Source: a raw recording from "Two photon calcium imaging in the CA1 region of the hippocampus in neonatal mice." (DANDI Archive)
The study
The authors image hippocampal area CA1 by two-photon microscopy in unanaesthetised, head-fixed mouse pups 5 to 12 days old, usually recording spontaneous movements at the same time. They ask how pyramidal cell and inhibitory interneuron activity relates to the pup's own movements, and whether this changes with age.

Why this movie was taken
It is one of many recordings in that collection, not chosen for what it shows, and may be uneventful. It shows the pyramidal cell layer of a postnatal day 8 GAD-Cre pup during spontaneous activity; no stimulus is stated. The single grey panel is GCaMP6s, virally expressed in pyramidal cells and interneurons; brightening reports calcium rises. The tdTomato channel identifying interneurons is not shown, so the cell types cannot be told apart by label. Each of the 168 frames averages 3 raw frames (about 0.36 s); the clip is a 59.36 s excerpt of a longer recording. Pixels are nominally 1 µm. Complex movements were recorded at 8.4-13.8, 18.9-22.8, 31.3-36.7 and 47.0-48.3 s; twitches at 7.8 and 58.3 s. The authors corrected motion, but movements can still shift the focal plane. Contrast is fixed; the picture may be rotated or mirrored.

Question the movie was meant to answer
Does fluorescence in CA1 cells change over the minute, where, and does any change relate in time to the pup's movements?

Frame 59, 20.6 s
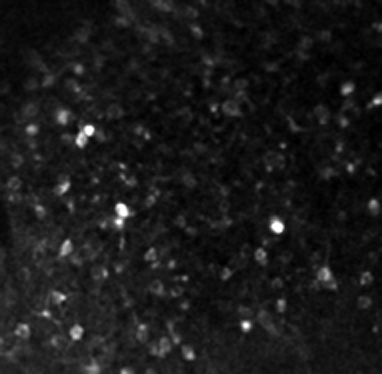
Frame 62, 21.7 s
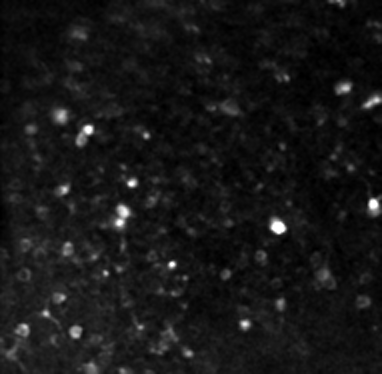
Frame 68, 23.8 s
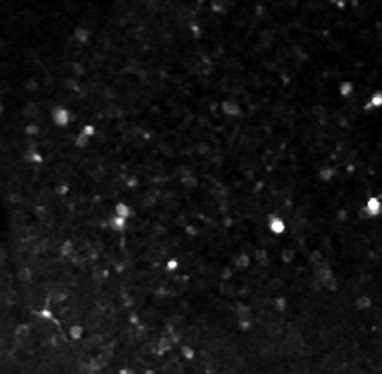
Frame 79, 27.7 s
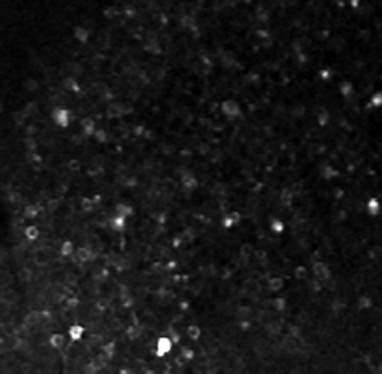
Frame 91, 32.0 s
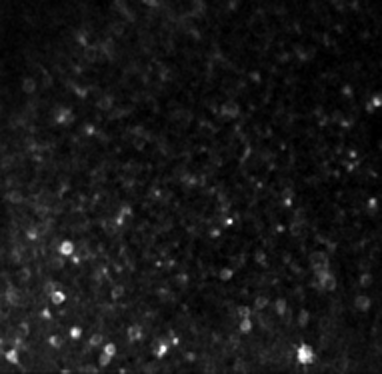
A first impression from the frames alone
A few distant cells enter a long calcium plateau during the second movement and stay bright through the population minimum. Most ringed somata fade within a few seconds. These three become or stay strongly bright between about 20.3 and 23.5 s, and are still among the brightest objects at 25.2-25.6 s, when only about 2% of sites are active. They decline only slowly over the next 10-20 s. The sparse-region soma climbs again around 33.4-34.5 s, and the edge soma is still bright near 50 s. This is far longer than GCaMP6s decay after one burst. It implies tonic firing, a plateau potential, slow extrusion or internal-store release in a minority of cells, started close together in time. Such cells could hold a trace of a movement for tens of seconds. A small lasting focal offset after the movement, or strong sensor expression with heavy buffering, could also contribute.

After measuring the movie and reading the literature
Bright cells fire repeatedly; no lasting plateau shown
In two of three brain cells that seemed to stay lit for tens of seconds after a mouse pup moved, the display's brightness limit and a second separate response account for most of the apparent plateau, while the third cell stayed active in bouts for about ten seconds.

The first reader saw three cells in a P8 pup's CA1 light up during the second complex movement and apparently stay lit for tens of seconds. If true, a few neurons would carry a trace of a movement long after it ended. All three do brighten, and unusually long, but none of the three shows a single uninterrupted plateau to frame 122.

The sparse-region soma (A), the edge soma (B) and the lower cell of the central pair (C) rise at 20-22 s and remain conspicuous at 25 s. In two of them, A and B, the flat top is the display ceiling. A fit to unclipped pixels shows both falling from about 23-24 s, as the movement ends. By 30.6 s A is at 6-9% and B at 16-21% of the level near 23 s, whichever of four templates is used. A control with artificial clipping recovered shape in five of six stretches, but amplitude in none, so only the shape is used. The bias in A and B slows the apparent decay, which is conservative here. A's time constant is about 3 s, B's 4-5.5 s; the source authors assume 2 s for this sensor.

Repetition supplies the rest. A and B have a second large event around 33.4 s, during the third movement, though a focus dip just before may hide its true start. B has a third at 47.6 s, in the fourth.

Several measurements go against the ordinary reading. Without clip correction B and C are still at about a third of their maximum at 30-31 s. Large events in A decay twice as slowly as small ones, so a few seconds of firing after movement, or nonlinear sensor behaviour, is likely. C, mostly unclipped, stays near two thirds of its reference level from 23 to 32 s with small re-rises. Bouts of firing are the simplest reading; this is inferred.

The movement link is weak in this clip. A and C respond clearly to two of four movements, B to four. Long clipped events start within movements in 12 of 20 cases (p=0.07), and onsets over all sites are not enriched (p=0.60). The paper's averages for young pups support a link in general.

Flat-topped events appear in four of five other movies, uncorrected. The nearest opened work is the source paper, which reports movement-linked activation, and the lab's method paper, which notes interneuron dynamics and summation. What remains new is one cell's bouts. Unclipped data for all 12,500 frames, with tdTomato, would settle it.

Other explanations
Lasting focal offset after movement: about 5%. Correlation recovers within 1-2 s and cells return to shape; focus explains the dips near 20 and 32 s and may mask true onset near 33 s.
Buffering or overexpression in solid-looking cells: partial contributor, about 25%. A and B look solid, but clipping and blur also hide a nucleus. Against it as the sole cause: A's small event and its clip-start decay have tau 1.5-1.7 s, against about 3 s for large ones. B's clip-start decay is 1.7 s, but its 8.5 s event is 2.8 s and bumpy. Nonlinear sensor behaviour could produce the same size dependence.
Sensor saturation besides display clipping: not testable here.
Continued tonic or barrage firing or a plateau potential: about 15% for A and B beyond a few seconds; about 30% for roughly 10 s in C. No voltage or identity data.
Store release or slow extrusion: about 5%; nothing discriminates it.
A special synchronous start in these three: not supported. Several hand-picked others rise at 20-22 s too (89,129; 122,209; 172,263; 346,88), some decaying to 1/e in 2.8-4.6 s.

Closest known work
Nearest opened: PMC9363116 (passages). Same dataset; movement-related activation of pyramidal cells and interneurons in young pups. It differs in giving population transients, not individual long events. What is left as new is only C's bouts of about 10 s, in one cell.
PMC7438055 (DeepCINAC; passages): same lab and preparation. Says interneurons and pyramidal cells show different calcium dynamics, chose a 100-frame window for interneuron rise and decay, and names summation and transients during decay as confounds. No movement-memory claim.
PMC3952511 (passages): persistent barrage firing in interneurons, in slices and anaesthetised P30-45 mice after strong current steps. Differs in age, induction and readout.
PMC8060029 (passages): GCaMP6s against spikes; excludes bursts above 5 spikes, so it does not calibrate these events.
PMC6861217 (abstract only): plateau potentials in OLM cells in vitro. PMC7486410 (abstract only): early-born hub GABA cells in CA1.

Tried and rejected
Halo-to-core regression: weak (r 0.25-0.84), contaminated by blur and neighbours. Replaced by the censored footprint fit, some frames of which fit poorly (r2 below 0.5). Its control under-recovers amplitude in 6 of 6 and fails on shape in 1 of 6, so I use it for shape only and drop its absolute peaks, including A's blurred 8,911 at 21.3 s.
My earlier statement that flat tops occur in all five other movies was wrong; the strict count is 4 of 5. My earlier times for the last decay values were about 0.4 s early; I now quote 30.6 s.
First registration failed on an argument error; redone in a check.
Tau of 13 s for C rejected because the trace re-rises.
Shuffle tests: all ROIs p=0.60; clipped long events 12 of 20, p=0.07. I did not shuffle only the three chosen cells, which would be circular.
Averaging and excerpting: 3-frame averaging (0.36 s) and 0.5 px smoothing cannot make events of several seconds. The fixed 8-bit contrast can and does make flat tops. The one-minute excerpt limits repeats to four complex movements and hides longer baselines.

